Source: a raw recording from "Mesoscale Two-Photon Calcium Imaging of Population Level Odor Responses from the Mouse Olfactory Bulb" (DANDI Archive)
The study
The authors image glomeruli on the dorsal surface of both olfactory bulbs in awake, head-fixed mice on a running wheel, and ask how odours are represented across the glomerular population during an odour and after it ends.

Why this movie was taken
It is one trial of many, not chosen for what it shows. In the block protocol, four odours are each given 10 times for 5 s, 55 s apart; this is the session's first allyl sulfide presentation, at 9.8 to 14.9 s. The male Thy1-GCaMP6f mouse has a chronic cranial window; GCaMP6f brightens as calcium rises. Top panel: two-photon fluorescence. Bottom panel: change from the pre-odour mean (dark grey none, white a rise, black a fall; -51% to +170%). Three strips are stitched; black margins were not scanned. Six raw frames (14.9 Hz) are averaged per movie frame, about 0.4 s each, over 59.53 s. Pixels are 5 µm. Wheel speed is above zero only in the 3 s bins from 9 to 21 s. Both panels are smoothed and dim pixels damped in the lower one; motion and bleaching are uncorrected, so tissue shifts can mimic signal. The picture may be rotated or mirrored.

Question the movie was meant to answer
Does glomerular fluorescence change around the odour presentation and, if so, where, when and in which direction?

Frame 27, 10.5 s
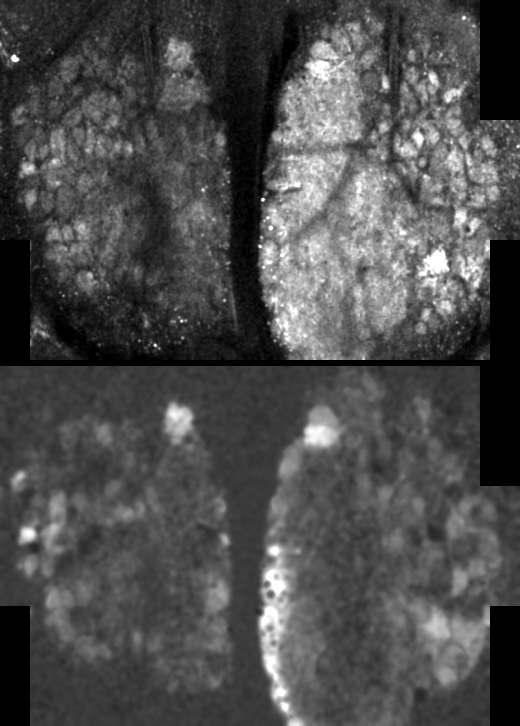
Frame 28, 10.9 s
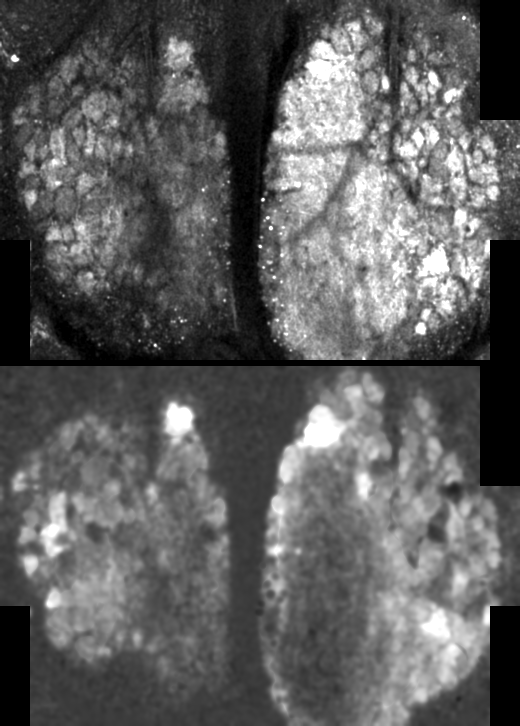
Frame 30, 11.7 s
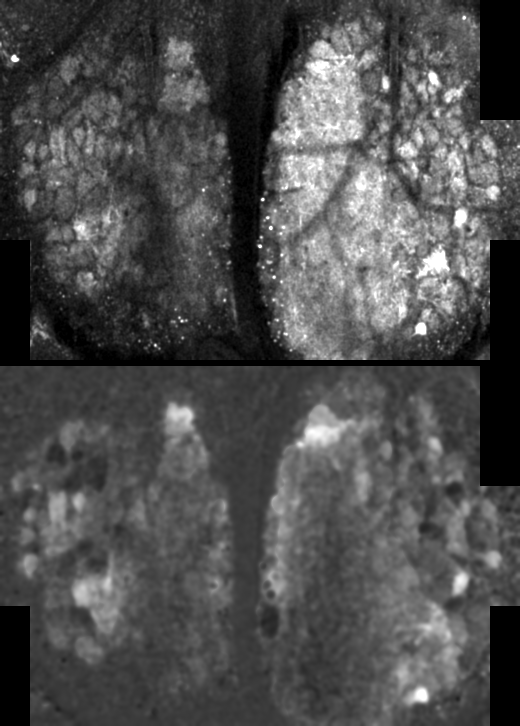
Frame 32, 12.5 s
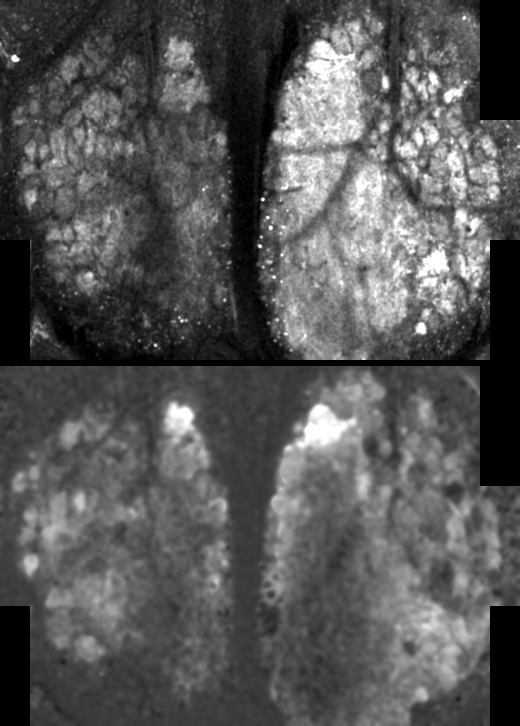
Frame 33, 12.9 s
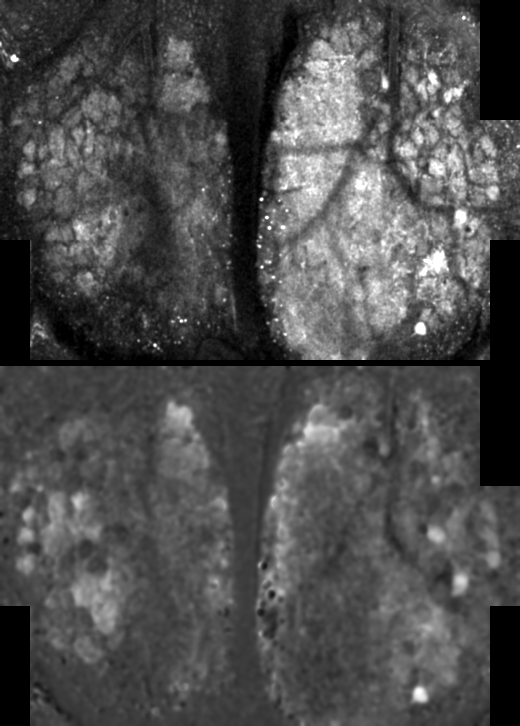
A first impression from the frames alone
Four lateral glomeruli in the two bulbs rise and fall as one unit, including synchronous dips. Seen: they dip together at 9.7-10.1 s, surge at 15.3, 17.3, 33.0 and 45.9 s and dip again at 35.0 s without odour or running; the notes give trace correlations of 0.93-0.97. Many neighbours do not follow. Established: a receptor's axons converge on about two glomeruli per bulb. Inference: this could be a functional fingerprint of one receptor type, read from spontaneous input alone, with dips marking loss of tonic sensory drive rather than lateral inhibition. The dip near odour onset might be a fast suppressive response to the odour, or a breathing pause.

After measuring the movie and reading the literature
Matching smell-map spots flicker together across both bulbs
In one mouse, a small constellation of spots in the left and right smell centres brightened and dimmed almost in unison, even with no odour applied, while most other spots did not, and the same constellation was found in all three of its recorded sessions.

What cannot be tested here comes first: breathing, nostril input and receptor identity were not available, so cause and the one-receptor claim are inference. Odour tuning, the one available identity test, gave a mixed result.

The bulb is a map in which each glomerulus collects axons of one receptor type, usually about two per bulb (established). The first reader saw four lateral glomeruli, two per bulb, moving together.

The movement is real. All four dip by 18-26% at frames 25-26, dip again at frame 88, and surge at 15.2, 32.8 and 45.5 s. The reader's refutation test, removing the common signal, left r at 0.81-0.89 in the quiet period. Only 6-7 of 143 other regions exceed 0.5. Averaging, smoothing and stitching cannot join scattered spots on both sides while skipping those between.

It repeats in 3 of 3 sessions of this one mouse. I first picked members by eye, so I then placed the four by vessels and tissue alone. In rec_16120028 all six pairs stay at 0.79-0.92. In rec_16120030 three of six exceed 0.6 and three fall to 0.08-0.20, where one spot is misplaced. Both beat random quartets (p = 0.0002). The whole left-by-right correlation pattern is also conserved, modestly (0.215 and 0.129).

The set is not four: four smaller glomeruli follow, one at 0.86-0.95 with a core member. One receptor with two glomeruli per bulb does not cover that. Same-bulb members on the right are tightest (0.96-0.98) and no mirror preference exists inside the group. A shared receptor would do this, and so would several similarly tuned receptors sampling the same air. I put one receptor at about one in five.

One breathing signal with unequal gain is not enough: two to four bilateral components exceed controls and lead on unseen data. Best partners are mirror-placed in 2 of 3 sessions of this mouse, also without the group in the main movie, and in 2 of 3 movies of other mice, more weakly. Pairs chosen from quiet activity shared methyl salicylate responses in one session (p = 0.017) but not the other (p = 0.93, poor placement).

The dips are unlikely to be odour suppression, since the set dips at 34.8 s too. Loss of tonic drive is plausible and untested.

The source paper passages do not report this. The nearest paper opened, PMC13116878, shows stable glomerulus-specific resting activity partly driven by airflow; selective bilateral co-fluctuation remains new within ten searches. Next: deposited ROI traces over inter-block periods, blind matching, then odour tuning and nostril block.

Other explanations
1. One receptor type, two glomeruli per bulb (the note's reading), about 20%.
For: no preference for the mirror partner (L1-R1/L1-R2 noise-corrected 0.88/0.86, 0.90/0.85, 0.72/0.68); R1-R2 0.96-0.98; similar responses of the four to methyl salicylate (-0.07 to -0.10, rec_16120030) and allyl sulfide (+0.24 to +0.33, main).
Against: four more glomeruli belong in main; R1 with the extra (412,76) reaches 0.94, 0.95 and 0.86; partialling out the extras leaves L1-R1 at 0.13, 0.28 and 0.18. A receptor's pair is normally one medial and one lateral (established; PMC7073388); all these are lateral, about 0.5-0.7 mm apart.
2. Similar odour tuning of several receptors to one ambient odour: part of the best explanation and not separable from airflow sensitivity here.
3. One global sniff or arousal signal with unequal gain as sole cause, about 5%. Against: several held-out bilateral components; (85,181) follows another course and pairs with (436,200) at 0.64.
4. Glomerulus-specific central (for example cholinergic) drive, about 10%. PMC13116878 supports such input; untested.
5. Lateral inhibition or fast odour suppression causing the first dip, under 5%: the same set dips at 34.8 s without odour, and frame 25 precedes or straddles the valve time.
6. Motion, focus, bleaching, stitching, averaging: about 1%.

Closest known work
Nearest: PMC13116878 (passages opened). Same: awake mice, glomerulus-specific resting activity stable over days, driven by sensory-neuron firing, airflow and cholinergic input, with a small ambient-odour part; nostril plugging lowers the same-side bulb. Differs: the passages report mean level per glomerulus, not which glomeruli fluctuate together. Left as new: selective co-fluctuation across bulbs, mirror-placed, with the layout conserved over sessions.
PMC7073388 (passages opened). Same: medial and lateral glomeruli of one receptor recorded together. Differs: found by trace-amine odours under anaesthesia, within a bulb.
PMC3610170 (passages opened). Same: sniff bursts move glomeruli in clean air. Differs: that signal is bulb-wide; ours survives its removal.
PMC7244196 (passages opened). Same: spontaneous glomerulus-specific synchronous ensembles. Differs: accessory bulb, no cross-bulb matching.
PMC9352350, PMC6933389, PMC13179059: openings of abstracts only; they concern maps from odour tuning, paired maps, and bilateral equalisation in tadpoles.

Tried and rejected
- Removing the tissue signal, slow trends and odour/run period did not abolish synchrony.
- L3 (83,187) shares the first dip but is not a core member: r 0.33-0.47.
- Circular-shift null for bilateral r: 95th percentile of the maximum 0.42-0.48.
- Mirror partner preference within the group: none found; the partials use members chosen by eye.
- By-eye members in other sessions: fit residual 1.7-5.8 px (rec_16120028), 0.8-10.3 px (rec_16120030); leave-one-out up to 8.7 and 16.5 px. Anatomy-only placement was then run to remove this bias.
- Translation-only placement was poor in rec_16120030 (similarity 0.049, below its shifted-layout maximum of 0.057; main pairs mostly near chance). Adding rotation raised it to 0.129; the odour-tuning test was not repeated with rotation.
- Odour-tuning test is one trial per session, and its odour window contains the same fluctuations, so its p = 0.017 is weak.
- Other mice: mirror test 29.9 vs 95.5 px, p = 0.0003 (rec_16120034, includes running); p = 0.007 (rec_16120032, 7 pairs, some near the midline); p = 0.17 (rec_16120036). ROIs there may be cells or edges.

